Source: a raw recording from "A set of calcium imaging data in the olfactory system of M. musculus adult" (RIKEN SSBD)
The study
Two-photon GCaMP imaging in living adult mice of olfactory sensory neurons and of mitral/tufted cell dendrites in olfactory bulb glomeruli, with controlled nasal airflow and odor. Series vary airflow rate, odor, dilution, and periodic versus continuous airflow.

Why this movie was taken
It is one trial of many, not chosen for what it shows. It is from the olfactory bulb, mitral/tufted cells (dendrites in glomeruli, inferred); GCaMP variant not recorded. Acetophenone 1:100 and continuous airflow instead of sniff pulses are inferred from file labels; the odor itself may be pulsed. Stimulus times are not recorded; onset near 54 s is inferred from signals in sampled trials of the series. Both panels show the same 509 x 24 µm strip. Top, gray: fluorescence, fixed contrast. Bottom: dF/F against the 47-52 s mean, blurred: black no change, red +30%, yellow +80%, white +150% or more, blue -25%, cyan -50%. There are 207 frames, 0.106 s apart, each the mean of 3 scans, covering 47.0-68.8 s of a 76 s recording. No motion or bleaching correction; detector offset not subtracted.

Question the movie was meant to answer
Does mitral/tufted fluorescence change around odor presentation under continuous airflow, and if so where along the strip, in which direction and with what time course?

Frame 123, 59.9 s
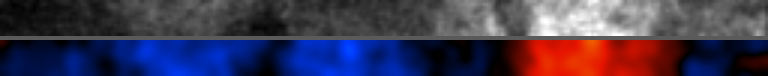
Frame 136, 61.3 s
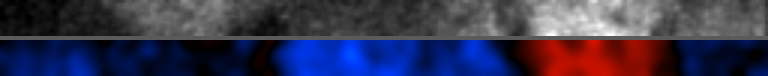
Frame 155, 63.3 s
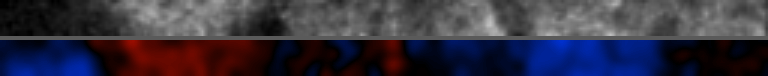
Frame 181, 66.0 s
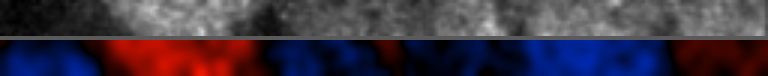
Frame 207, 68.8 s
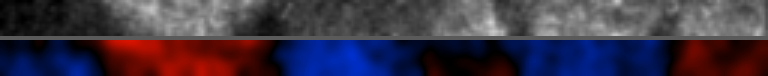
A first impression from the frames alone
A suppressed glomerulus switches sign and stays raised for at least 6 s. Seen: the patch sits near -15 to -19% until about 60.4 s, crosses baseline by 61.5 s, reaches +11% at 63.3 s and about +20% at 66.0 s, and is still about +17 to +23% at the end, with the whole patch sharing the change. Inference: this outlasts the suppression itself and keeps growing, unlike a short post-inhibitory rebound. A glomerular off response, lasting disinhibition or renewed tonic input fit better. It starts before the brightest patch's final peak, so that neighbour's fall cannot trigger it.

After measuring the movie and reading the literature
A silenced odor-map unit rebounds after the odor
In one recording from a mouse's smell-processing centre, one unit that went quiet during a response to odor became brighter than before when that response ended and stayed bright for at least five seconds, which resembles an odor afterimage that has already been described.

When an odor arrives, some glomeruli of the olfactory bulb are driven and others silenced. This movie shows one silenced glomerulus-like patch afterwards, in mitral/tufted dendrites, under what the labels say is continuous airflow. It is one patch in one trial; no valve times, airflow record, no-odor trial or second movie exist to test the cause.

The first reader's description holds. The patch sits at -17.1 ± 1.3% from 56 to 60 s, departs at frame 128 (60.44 s), reaches baseline at about 61.5 s and +11% at 63.3 s. All 53 frames from then to the end exceed every frame before the odor. The sustained overshoot is secure for 5.5 s rather than 6, and it saturates (tau about 2.4 s, plateau near +19%) rather than clearly growing to the end.

Lateral movement is excluded: shift is under 0.1 pixel, and a 1 pixel shift would have been detected. Baseline choice and display do not make the rise, and other patches fall meanwhile. A mild change of focus is not fully excluded: the patch's pattern correlates 0.94 late against 0.98 within baseline, about what slight blur would give, although its neighbours keep 0.96-0.99.

The timing suggests odor offset. Patches D and E alternate at about 1.66 Hz; D's last peak is at 60.23 s, and the silenced patch is released as the rhythm ends. At 63-64 s, 6 of 6 patches have the opposite sign to their mean response (r = -0.96). This inversion does not last across the strip: after 66 s it depends on this patch and E, and the other clearly suppressed patch, C, returns to -10%. So 1 of 2 clearly suppressed patches stays raised.

I infer an off response; release from inhibition is the likely mechanism but untested. Recovered sensory input, a breathing or airflow change, and spontaneous change remain possible. The reader is right that E's fall cannot start the rise, but D falls just then, and E's drop below baseline accompanies the overshoot, so neighbours are not excluded.

This kind of event is in print. Moss and colleagues (PMC13066794) imaged the same dendrites, with acetophenone among their odors, and report excitation of glomeruli after suppression, anticorrelated ON and OFF patterns, and persistence for seconds. Imposed continuous airflow is the main difference left. Mitral-cell off responses are older still (PMC4219419). The source paper was not found in open text. The brightness change is real, and of a kind already known.

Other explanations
1. Renewed or increased tonic sensory input, because the odor inhibited this glomerulus's own sensory neurons and they recover above baseline (about 13%). For: high resting fluorescence (F0 31.8 against 7.6 in the dim end), suppression tonic with only small ripple. Untested: sensory axons were not imaged.

2. A change of airflow or breathing state at or after offset (about 9%). For: the about 1.66 Hz modulation stops at about 60.4 s, and sniff bursts can produce apparent offset responses (PMC3610170). Against: patches change in opposite directions. Neither breathing nor airflow was recorded.

3. Spontaneous slow change of the patch (about 8%). For: one trial, only 7 s of pre-odor record; C and F also change slowly late. Against: no pre-odor trend (0.02 ± 0.13 %/s), and the switch is timed to the end of the rhythm.

4. Focus or lateral drift (about 4%). Lateral: excluded above about 0.1 px. Axial: a small change is not excluded by P's pattern (0.94 against 0.98 at baseline), and dim-end correlation falls to 0.65-0.73, though that region is near the display floor. Against: gap, D, E, F keep 0.96-0.99 and the change begins at the end of the rhythm.

5. Short post-inhibitory rebound alone (about 1%). Against: tau 2.4 s and at least 5.5 s raised.

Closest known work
Nearest: PMC13066794 (Moss et al., iScience 2026; opened). Same: mouse mitral/tufted dendrites in glomeruli, two-photon GCaMP6f, acetophenone among the odors, 5 s odor; 'rebound excitation of glomeruli after suppression during odor presentations', anticorrelated ON and OFF population patterns (median angle 123.8°), persistence for several seconds, and for the whole inter-trial interval when odor is repeated; release of odor-evoked inhibition is proposed. Differs: awake mice, passive odor delivery without the imposed continuous airflow inferred here, trial averages. Left as new: only the airflow condition (itself inferred from a label) and a time constant for one patch in one trial; I read passages, not the figures, so that paper may show such time courses.

PMC4219419 (opened by passages): mitral cells occasionally show off responses; none in almost 1000 external tufted cell-odor pairs. Somata, not glomeruli.

PMC3610170 (opened by passages): glomerular mitral/tufted imaging; apparent offset responses can come from sniff bursts.

PMC8127944 (opened by passages): analysis includes 1 s after the plume because inhibition can induce tufted-cell rebound.

PMC6397952 (opened by passages): mitral/tufted cells selective for concentration decrements, at the one-sniff scale.

PMC3578271 (abstract only): juxtaglomerular neurons encode odor offset.

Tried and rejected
Lateral drift by sub-pixel registration: no shift; positive control with synthetic shifts and blurs shows the test would detect 1 px shift but not a mild blur. Repeated frames and saturation: none relevant. Display scaling and choice of baseline window: do not change the result. Global gain or bleaching: patches move in opposite directions, no pre-odor trend in P. Continued growth to the end: not established after 66 s. Light spilling from the dim end: it is below baseline then. A lasting inversion of the whole strip: rejected after 66 s once P, or P and E, are left out. In the 61.5-62.5 s window the profile correlates only -0.27 with the response, so the inversion is not immediate. Positive control: the same traces resolve the D/E alternation and C's onset burst. A first registration attempt failed on a library argument.

